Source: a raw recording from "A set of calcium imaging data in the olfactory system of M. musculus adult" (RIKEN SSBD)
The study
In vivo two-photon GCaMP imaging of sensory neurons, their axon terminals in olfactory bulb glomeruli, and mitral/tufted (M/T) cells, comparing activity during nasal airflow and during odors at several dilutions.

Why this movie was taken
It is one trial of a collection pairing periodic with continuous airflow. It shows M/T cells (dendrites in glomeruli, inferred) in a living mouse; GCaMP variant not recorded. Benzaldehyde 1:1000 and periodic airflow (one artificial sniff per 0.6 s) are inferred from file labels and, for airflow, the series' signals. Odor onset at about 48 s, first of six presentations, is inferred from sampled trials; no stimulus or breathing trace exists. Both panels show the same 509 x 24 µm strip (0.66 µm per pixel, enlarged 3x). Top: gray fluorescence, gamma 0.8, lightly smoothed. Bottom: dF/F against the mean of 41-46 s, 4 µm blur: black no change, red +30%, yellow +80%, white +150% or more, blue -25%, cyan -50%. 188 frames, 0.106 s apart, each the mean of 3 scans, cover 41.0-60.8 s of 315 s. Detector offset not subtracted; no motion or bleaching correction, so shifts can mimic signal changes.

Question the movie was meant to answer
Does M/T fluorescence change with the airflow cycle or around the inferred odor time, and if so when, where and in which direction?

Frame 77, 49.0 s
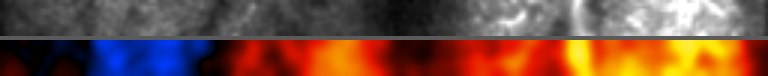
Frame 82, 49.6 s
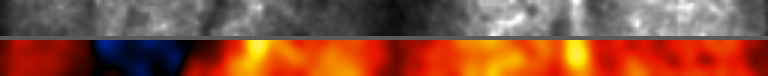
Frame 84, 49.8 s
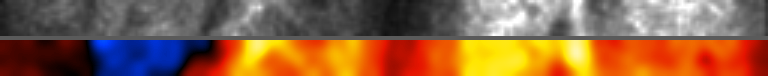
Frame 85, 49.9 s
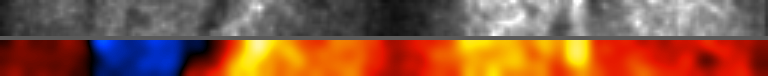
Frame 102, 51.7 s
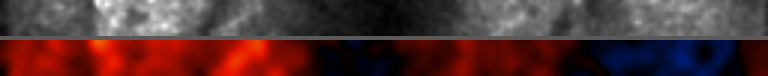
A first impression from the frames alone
Several glomerular regions switch state within about one airflow cycle, as expected for an odor-offset or falling-concentration response. Seen: between 50.0 and 50.5 s the outer tufts go from excited to slightly below baseline. The narrow process loses most of its signal, and the dendrites nearest the gap drop from strong excitation to about baseline. Over the same interval the tuft beside the end patch goes from clearly below to above baseline. The inner tufts and the dendrites beside that tuft stay excited; the latter drop later, near 51.4 s. The notes treat these as separate local events. Inference: they could share one cause, odor falling in the nose, with less sensitive glomeruli dropping out at about 50.2 s and more sensitive ones at about 51.4 s. The suppressed tuft's late rise would then be an OFF response, or direct excitation by low odor after high odor had suppressed its input (sensory antagonism, saturation or interglomerular inhibition). It shows no brief excitation while odor is arriving, so a simple low-concentration explanation would also need a fast rise or hysteresis. Odor duration is not recorded.

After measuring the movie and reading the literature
Suppressed glomerulus turns on as neighbours switch off
In both of two recordings of one strip of a mouse olfactory bulb, excited regions fell silent in the same order after an odor response began, and a neighbouring region that had been suppressed became more active than normal as the earliest ones faded; the cause, possibly the end of the odor pulse, was not tested.

What is missing comes first: no stimulus trace, no other dilution and no later presentation could be examined, so neither odor offset nor falling concentration was tested. The evidence is one field and one presentation in each of two movies.

Within that, the reversal is real. Benzaldehyde excites several mitral/tufted territories while the tuft beside the end patch sits about 21% below baseline. Within two frames of 50.04 s it reaches +38%, and it stays near +31% until about 52 s. All 8 sub-regions reverse, and both phases lie outside the range of quiet periods. Under continuous airflow the same tuft goes from -14% to +31%, crossing zero at about 50.0 s, again in 8 of 8 sub-regions. Image shifts are below 0.7 pixel and neighbours move in opposite directions. Averaging three scans limits timing to about 0.1 s but cannot reverse a sign.

The excited regions fall to half-peak in the same order in both movies: outer tufts, narrow process, gap-side dendrites, inner tufts, tuft-side dendrites. In periodic flow the first three respond on two sniffs, miss the third, and decay with time constants of 0.28-0.31 s. The last keeps responding for about another 1.4 s.

Other measurements narrow the first reader's account. The outer tufts had been declining since the first sniff, and their dip is partly drift. The inner tufts decline too. Near-simultaneous switching holds in one of two movies: the first three half-falls span 0.24 s in periodic flow but 0.62 s in continuous flow. Four regions end earlier in continuous flow, the inner tufts later. The end patch fits no simple scheme. The tuft's rise is abrupt only with periodic flow.

A falling odor remains the most economical common cause, at about 55%. Region-specific adaptation is a serious rival at about 35%, helped by the early, separate decay of the outer tufts. The proposed sensitivity order was never measured; rise and fall order correlate only weakly with five regions (p=0.28 and 0.19). For the tuft, release from inhibition, delayed excitation and excitation by low odor are not separated. The last is less favoured, since no excitation precedes suppression in either movie.

The probable source paper could not be opened. The nearest paper read, PMC3578271, already reports inhibited and OFF glomerular regions; mitral off-responses (PMC4219419) and responses to concentration decrements (PMC6397952) are also in print. What remains is one repeated example of suppression followed by excitation beside neighbours that end in a fixed order. The decisive check is whether weaker benzaldehyde excites this tuft from the start.

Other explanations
Rivals 1 and main are about the common driver; 2-4 are about the tuft and overlap with them. 
1. Region-specific adaptation or inhibition at steady or slowly falling odor (about 35%). For: outer tufts decline from the first sniff, early and separately in continuous flow. Against: in periodic flow three regions and the tuft change within about 0.3 s. Not excluded. 
2. Release of lateral inhibition and rebound (about 40%). For: the tuft crosses zero within about 0.1-0.2 s of the half-fall of the narrow process and gap-side dendrites in both movies. Against: +30% for about 2 s is long for a rebound; outer tufts fall much earlier in continuous flow; no causal test; PMC8059884 reports that MT calcium suppression was nearly always accompanied by suppressed glutamate. 
3. Low odor excites, high odor suppresses: antagonism, saturation or non-monotonic response (about 20%). For: late excitation outlasts the fast group. Against: no excitation precedes suppression in either movie (0 of 2); the tuft is already at -14% at 48.76 s. 
4. Delayed or polysynaptic excitation overriding suppression (about 25%). For: partial recovery at 49.4-49.6 s in both movies. 
5. Motion, focus, gain, saturation or frame artefact (<3%): in-plane shift <0.7 px, opposite signs in neighbours, repeats. Axial motion was not measured directly. 
6. Ordinary sniff rhythm: rejected; ten-frame means lie outside the quiet range in both movies.

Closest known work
Nearest: PMC3578271 (opened, selected passages). Two-photon imaging of mouse juxtaglomerular cells and glomerular regions; OFF responses verified with three stimulus durations; of 91 responding glomerular regions 87% ON, 11% inhibited, 2% OFF. Same: OFF excitation and inhibition in glomerular regions. Differs: cell class and odor; passages read do not describe one region inhibited then excited, nor sniff-resolved neighbour order. That combination, in one field, is all that is left as new, and OFF is not proven here. 
PMC4219419 (opened, passages): mitral cells occasionally show off-responses; none in almost 1000 tufted-cell pairs. Differs: somata. 
PMC8059884 (opened, passages): adapting, facilitating, suppressive and biphasic glomerular glutamate; MT calcium suppression mirrors it. Differs: offset reversal not described in passages read. 
PMC6397952 (opened, passages): a subset of M/T cells responds to concentration decrements, OFF-like. Differs: spikes, deliberate steps. 
PMC11908152 (opened, passages): MTC glomeruli, benzaldehyde among odors, monotonic and non-monotonic dose responses; its increasing-then-decreasing type stays excited at high odor, so no direct match. 
PMC6597857 (opened, passages): inhalation-linked suppression. 
PMC7335155 (opened, passages): OSN antagonism in mixtures; context only. 
PMC3610170 and PMC8127944 (opened, passages): apparent offset responses from sniff bursts; offset dynamics excluded.

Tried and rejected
- Image shift, gain, saturation, repeated frames: not supported. Axial motion not directly measurable. 
- Display or averaging: frames are means of 3 scans, so timing is limited to about 0.1 s and a fast jump could look slower, not reverse sign. I used the lightly smoothed gray panel, not the 4 um-blurred map; 8 of 8 sub-regions agree; assumed offsets do not change signs. Excerpting (20 s of 315 s, first presentation only) cannot create the reversal but hides whether it repeats. 
- Sniff phase as cause: order persists without periodic flow. 
- Brief early excitation of the tuft: none beyond ordinary fluctuation. 
- "All regions switch in one cycle": narrowed; fails for outer and inner tufts and in continuous flow. 
- My first draft's claim that the tuft-side fall has a tau similar to the others: withdrawn. 
- Part of a check's continuous output was truncated; checks re-measured it. 
- Dilution series, six presentations, measured odor pulse: not available.

